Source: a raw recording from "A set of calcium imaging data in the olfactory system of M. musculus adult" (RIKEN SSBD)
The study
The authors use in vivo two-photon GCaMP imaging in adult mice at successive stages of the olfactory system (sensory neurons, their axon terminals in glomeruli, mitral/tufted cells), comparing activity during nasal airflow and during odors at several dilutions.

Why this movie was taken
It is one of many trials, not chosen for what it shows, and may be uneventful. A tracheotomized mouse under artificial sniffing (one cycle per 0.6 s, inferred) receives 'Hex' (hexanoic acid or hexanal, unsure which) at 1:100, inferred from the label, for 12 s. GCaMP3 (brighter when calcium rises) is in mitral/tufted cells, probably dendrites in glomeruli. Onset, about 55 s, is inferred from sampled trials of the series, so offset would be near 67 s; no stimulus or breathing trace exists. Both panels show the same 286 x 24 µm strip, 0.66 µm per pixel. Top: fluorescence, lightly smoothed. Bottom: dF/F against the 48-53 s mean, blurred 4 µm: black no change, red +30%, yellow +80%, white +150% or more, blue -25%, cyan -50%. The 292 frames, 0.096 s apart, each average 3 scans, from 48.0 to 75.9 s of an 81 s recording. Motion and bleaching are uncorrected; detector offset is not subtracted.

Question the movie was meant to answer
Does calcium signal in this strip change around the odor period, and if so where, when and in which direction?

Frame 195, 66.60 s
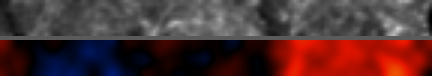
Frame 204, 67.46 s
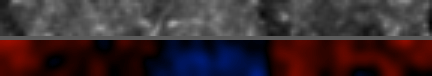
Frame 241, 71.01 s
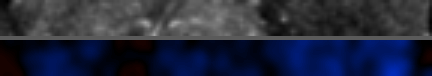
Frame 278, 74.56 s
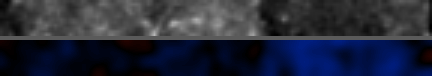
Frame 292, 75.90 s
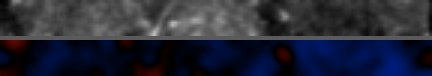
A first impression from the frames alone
The glomerular territory driven hardest by odor then loses resting calcium and most of its airflow rhythm, while the farthest territory keeps following air. Seen: beyond the gap the signal passes through baseline near 67.65 s and stays about 5-12% below it to the end. The sniff-locked swing there is nearly gone, while the farthest tufts still pulse every 0.6 s. Known: odor exposure can adapt sensory neurons, and glomerular interneurons can inhibit sensory-axon terminals. Inference: part of the pre-odor brightness was airflow-driven activity, and odor exposure shut it off, leaving an input-specific after-effect on the mechanical response. If air and odor responses share the same sensory transduction, odor adaptation should silence both, as seen here. Shared bleaching scales F and so should not flatten a fractional rhythm. Bleaching of a calcium-bound pool, or a changed share of background light, could contribute.

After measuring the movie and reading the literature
Strongly odor-driven bulb region falls quiet after odor
In four of four odor trials at one imaging site, the mouse olfactory-bulb region that responded most stayed below its starting brightness for at least 8 seconds after the odor and lost about 70% of its sniff-locked rhythm, more than its neighbours lost, though whether the odor itself causes this is untested.

What could not be tested comes first. There is no blank-air or low-dose trial and no recording of sensory axons, so the need for odor and the mechanism remain inferred. All counts come from one imaging field.

Before the odor, every territory of this mitral/tufted strip pulses at 1.67 Hz, the inferred sniff rate, on top of slower irregular fluctuations. The tissue beyond the dark gap responds most to odor. Afterwards it does not simply return to rest. Over four of four trials its rhythm falls to 26-32% of its former size, while the far-left territory keeps 58-77%. All 44 post-odor cycle means lie below the pre-odor minimum, and 36 of 44 cycle swings do; in the main movie only 4 of 11 swings do, because one early cycle was also small. The rhythm that remains is above noise and keeps its phase in the main movie.

The difference between territories holds in each trial (p 0.0002-0.004) and survives division by current brightness for two assumed dark levels. Bleaching is unlikely, because brightness and rhythm are back in later trials. In-plane motion is small and the spatial pattern is kept; axial shift is untested. Averaging three scans treats before and after alike, and the excerpt only hides later recovery.

The first reading needs three changes. Slow fluctuations beyond the gap collapse too, so the loss is not specific to airflow. The other territories also dip and weaken. And the effect is not shown to scale with odor drive: the middle territory responds more than the far left without consistently losing more rhythm, and correlations across columns weaken or vanish left of the gap. What is seen is one territory differing from two others. Loss of level and loss of rhythm may be one event, because swing size tracks level before odor; extrapolating that relation accounts for the whole loss in two of four trials.

The cause is inferred. Adapted sensory neurons would respond less to air as well as odor, since mechanical and odor responses are thought to share transduction (established knowledge; work cited). Inhibition within the bulb would look the same here. In rats, blocking the olfactory nerve left resting activity unchanged, a caution against a purely peripheral account.

The nearest paper opened, PMC4585128, already shows lasting depression of odor-driven glomeruli, tested with later odor pulses and ascribed to sensory adaptation. What I did not find in print is the loss of resting level and sniff rhythm in plain air just after odor. The probable source paper could not be read and may show it.

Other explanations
1. Photobleaching: under 5%. Level and amplitude are restored in the next trials; pre-odor slope beyond the gap is -0.04 to -0.24%/s in three trials but -1.04%/s in trial 11, so part of trial 11's deficit may be drift.

2. Focus or motion: about 5%. In-plane motion is small and pattern is kept; upper and lower strip halves agree. Axial shift cannot be tested. Trial 11 drifted about 1.3 px; the steadier three agree.

3. Weaker nasal airflow after the valve closes: may explain the shared loss (far left 23-42%), not the extra loss beyond the gap. About 20% as contributor, under 5% as sole cause. No airflow trace exists.

4. Non-linear indicator at low calcium: about 50% as contributor. Swing tracks level before odor (r 0.51-0.93); extrapolation accounts for the whole post loss in 2 of 4 trials (13, 15), only part in 11 and 14 (predicted 5.1 and 4.1, seen 2.6 and 2.4). The extrapolation leaves the sampled range. Level loss and rhythm loss are therefore not two independent findings.

5. Light from neighbours: may supply some residual rhythm, but in the main movie the residual keeps its own phase (-153 deg), not the far-left phase (-118 deg).

6. Adaptation specific to a mechanical response: cannot be told from general silencing, and the loss of non-rhythmic fluctuations speaks against a purely rhythm-specific effect.

7. Processing: averaging 3 scans gives 0.096 s frames, about 6 per sniff, the same before and after, so it cannot remove a rhythm selectively. The 4 µm blur mixes only near neighbours. Colour clipping lies above +150%, outside the windows used. Unsubtracted detector offset changes sizes, not the contrast between territories for the two dark levels tried. The excerpt ends at 75.9 s of 81 s and hides later recovery.

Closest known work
PMC4585128 (opened, passages): closest. GCaMP2 in mouse mitral/tufted cells; a 30 s odor reduces later responses of the same glomeruli to about 70% at 1 min, recovering by about 6 min, attributed to sensory-neuron adaptation. Same: lasting post-odor depression in odor-driven glomeruli. Left as new: resting level and sniff rhythm in plain air just after a 12 s odor, compared between territories.

PMC3027679 (opened, passages): imposed nasal airflow in tracheotomized rats entrains mitral/tufted cells. Same: air-driven rhythm; passages read report no loss after odor.

PMC7378796 (opened, passages): sniff-locked calcium without odor in sensory and projection neurons, citing Grosmaitre 2007, Connelly 2015 and Iwata 2017. No after-effect in the passages.

PMC3166066 (opened, passages): olfactory-nerve block in rats left spontaneous firing and its respiratory locking unchanged; a caution against a purely peripheral account, though those rats breathed freely.

PMC5719977, PMC4672005, PMC3610170 (opened, passages): adaptation to continuous odor, or sniff-linked offset responses; this measurement not found.

Patterson 2013 odor 'afterimage' (PMC3761593): not in the open collection, not read.

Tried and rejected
Bleaching: rejected by recovery across trials. In-plane motion: rejected by registration. Duplicated frames and saturation: none of note. Complete loss of rhythm: rejected, a phase-stable residual of about 1 point is well above noise. Rhythm-specific loss: rejected, slow fluctuations also fall. Smooth scaling of rhythm loss with odor drive, claimed in my first draft: withdrawn, since it fails left of the gap and between middle and far left. Pre-odor rhythm size as predictor of deficit: no correlation. Division by lower post-odor brightness: does not remove the effect.

